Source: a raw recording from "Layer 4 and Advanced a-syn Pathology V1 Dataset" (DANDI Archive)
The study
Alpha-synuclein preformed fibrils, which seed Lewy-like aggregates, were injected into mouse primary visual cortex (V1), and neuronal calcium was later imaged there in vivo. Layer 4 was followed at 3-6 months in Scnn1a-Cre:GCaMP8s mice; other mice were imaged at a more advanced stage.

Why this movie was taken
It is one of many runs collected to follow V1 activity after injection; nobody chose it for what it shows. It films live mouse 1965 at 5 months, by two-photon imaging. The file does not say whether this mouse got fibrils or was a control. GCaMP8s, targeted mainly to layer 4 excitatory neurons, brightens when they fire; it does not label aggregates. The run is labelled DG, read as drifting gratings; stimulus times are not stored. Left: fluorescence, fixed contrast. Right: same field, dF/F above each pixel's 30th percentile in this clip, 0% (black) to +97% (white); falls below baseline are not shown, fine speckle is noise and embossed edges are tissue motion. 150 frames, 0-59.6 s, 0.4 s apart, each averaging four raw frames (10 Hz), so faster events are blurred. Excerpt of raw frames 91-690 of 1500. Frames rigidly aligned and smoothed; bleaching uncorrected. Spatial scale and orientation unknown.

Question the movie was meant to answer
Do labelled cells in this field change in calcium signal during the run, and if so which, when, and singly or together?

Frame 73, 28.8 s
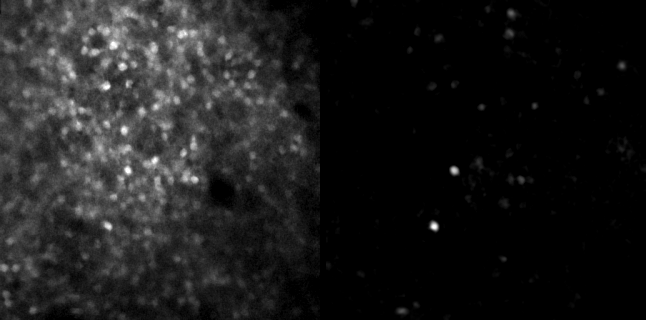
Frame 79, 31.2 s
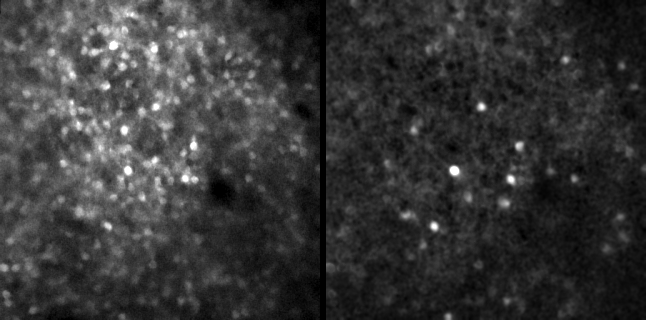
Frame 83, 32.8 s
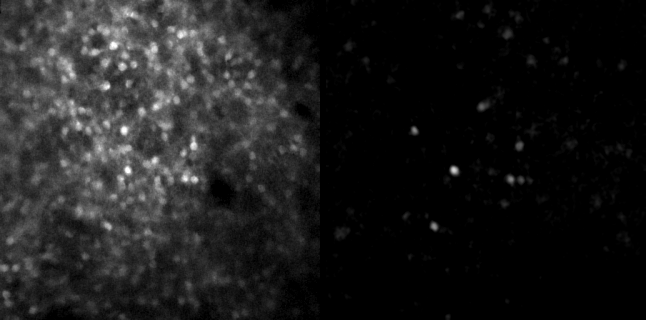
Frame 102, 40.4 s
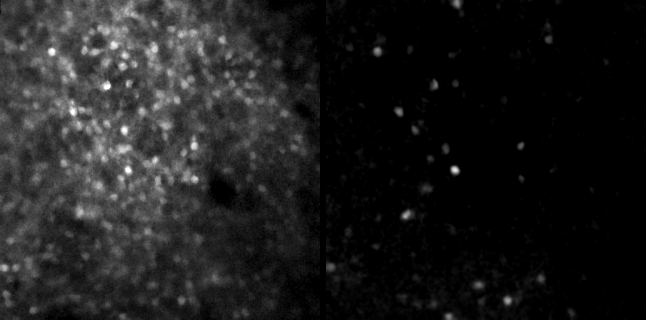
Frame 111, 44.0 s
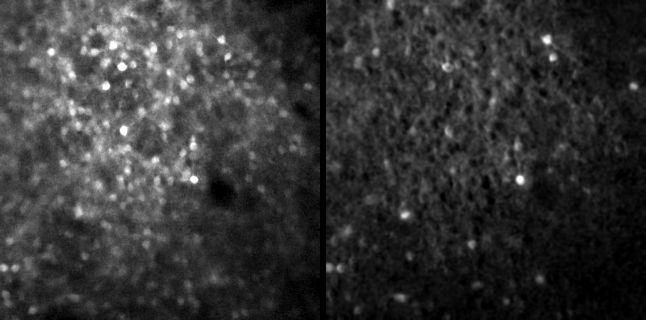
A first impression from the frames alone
A layer 4 neuron stays raised for about 16 s, through both phases of the 4 s rhythm. Seen: the soma becomes the strongest cluster cell at 26.4-27.2 s. It stays raised in the lulls at 28.8, 32.8-34.0, 37.2 and 40.8 s, swells with the shared rises (31.2, 35.6, 38.8 s) and is weak by 42.4 s. Its floor is therefore lifted across about four cycles, with a cyclic part on top that may be only added haze. Known: GCaMP8s clears in a fraction of a second, so sensor lag cannot hold the signal up. Inference: continued firing not tied to one grating, from sustained recurrent drive, an untuned or hyperexcitable cell, or slow calcium clearance. Hyperactive cells would matter in an alpha-synuclein study, but treatment is unknown and one cell proves nothing.

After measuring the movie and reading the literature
One neuron stays bright for about 17 seconds
One brain cell stayed bright for 16 to 18 seconds across four cycles of a shared 4-second rhythm, but the movie cannot show whether it kept firing throughout or fired in bursts whose signal faded slowly.

What cannot be decided comes first. Whether this neuron fires between the shared rises needs raw 10 Hz traces, and its cause needs stimulus times and treatment; none is available. The tests that could be run disagree.

What is seen: one soma of 356 brightens at about 26.5 s and stays raised for 16.4-18.0 s, in six of six combinations of threshold and neuropil coefficient. In the whole soma it does not return to baseline in the lulls of the 4 s rhythm. The 11 nearest somata barely change and the image shifts by no more than 0.3 px. The reader's sighting is therefore confirmed, except that the signal is still about half its peak at 42.4 s and tapers until about 45 s. The reader's suspicion that the cyclic part is only haze is probably wrong: in never-clipped pixels the slope on neuropil rises from 1.10 to 1.71 and returns to 1.06, a gain matched by 2 of 354 other soma positions.

What limits it: the brightest pixels are clipped, so the top's flatness means nothing, and in the unclipped rim at coefficient 0.7 the lowest lull (0.13) does not exceed the earlier maximum (0.15). Averaging four raw frames blurs bursts within 0.4 s but cannot bridge lulls of 1-2 s. Rigid alignment leaves axial motion, which may add to the cycle. The baseline is set within a 60 s excerpt, so the cell's habitual level is unknown.

The reader argued that a fast sensor excludes lag. Published half-decay is about 0.14 s, but falls here are slower, with median half-falls of 1.2-2.2 s. This cell's own falls mostly have time constants of 2-4 s. At 3.7 s, lulls need only 5-34% of the input in the rises; at 1-1.5 s they need 22-76%. I put continued, weaker firing at about 50% and bursts with slow clearance at about 40%.

Is it special? Bouts of 8 s or more above 30% occur in 5 of 5 other movies (33 of 465 active cells). Bouts of 12 s or more above 40% occur in 2 of 142 cells here and 1 of 465 elsewhere, in the same mouse; the spontaneous run has 5 of 93 at 30% but none at 40%. So long bouts are common, while one this strong and long is rare in the six movies.

The nearest study opened reports more activity but unchanged transient kinetics in fibril-seeded somatosensory cortex. What is left as new is a single long bout, without a mechanism and with no bearing on alpha-synuclein.

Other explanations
1) Bursts in each cycle with slow apparent calcium clearance (2-4 s) and little lull firing, about 40%: fits the cell's own fall rates. Against: with the whole soma the lulls still need 25-34% of the input at 3.7 s, though clipping inflates this. 2) jGCaMP8s lag alone, under 3%: published in vivo half-decay median 0.14 s, maximum 0.67 s. But half-falls here have medians of 1.2-2.2 s, so the sensor's published speed does not exclude slow cell clearance. 3) Ordered gratings crossing a broad tuning curve: untested, no stimulus times. Adjacent-cycle population correlation is 0.65, but 0.62 in the spontaneous run, so it does not support stimulus order. 4) Drift, depth change or haze as the whole cause, about 5%: neighbours are flat; the surroundings' correlation falls slightly to 0.95-0.97. Small axial motion could add to the cyclic part. 5) Sustained recurrent drive or behavioural state: untested. 6) Alpha-synuclein hyperactivity: untested, treatment unknown, one cell. Percentages cover firing pattern (favoured, 1, 2, 4); 3, 5 and 6 are possible causes of it.

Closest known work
Nearest opened: PMC8643497 (passages). Same: fibril seeding, single-cell two-photon calcium in cortex. It reports more spontaneous activity and synchrony and larger transients, with unchanged decay kinetics, and cites slower decay in an alpha-synuclein-overexpressing mouse. Differs: layer 2/3 somatosensory cortex, controls, no multi-cycle single-cell bout in the passages read. What is left as new here is one 16-18 s layer 4 bout, without mechanism. PMC10060165 (passages): jGCaMP8s in mouse V1 with gratings, half-decay quartiles 0.059-0.24 s; no such bout in the passages read. PMC11785254 (passages): fibril-related cortical hyperexcitability, citing Khan 2024 for GCaMP6 imaging. PMC11685769 (Khan 2024): not in the open collection, not read. PMC11733020 (abstract opening only): aggregate-bearing motor cortical neurons hyperexcitable. PMC10781645 (abstract opening only): ultraslow entorhinal sequences, a different area.

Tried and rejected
Corrected from my first version: the claim that similarly long bouts occur in a spontaneous run. It holds at 30% dF/F (5 of 93 cells at 12 s or more) and fails at 40% (0 of 93). Also the claim of ordinary clearance from the 1.6 s final fall: 2.0-4.0 s when measured relative to peak with several neuropil coefficients. Earlier counts included bouts cut by the clip edge; a check excludes them. Ordered-stimulus test: not discriminating. Recurrence of population patterns: no clear return in the main clip. Re-finding the cell in rec_16239373 and rec_16239365: registration failed, r 0.27 and 0.21. Whole-soma early decay constants of 8-16 s: distorted by clipping. No search was left for the slow-decay transgenic study.

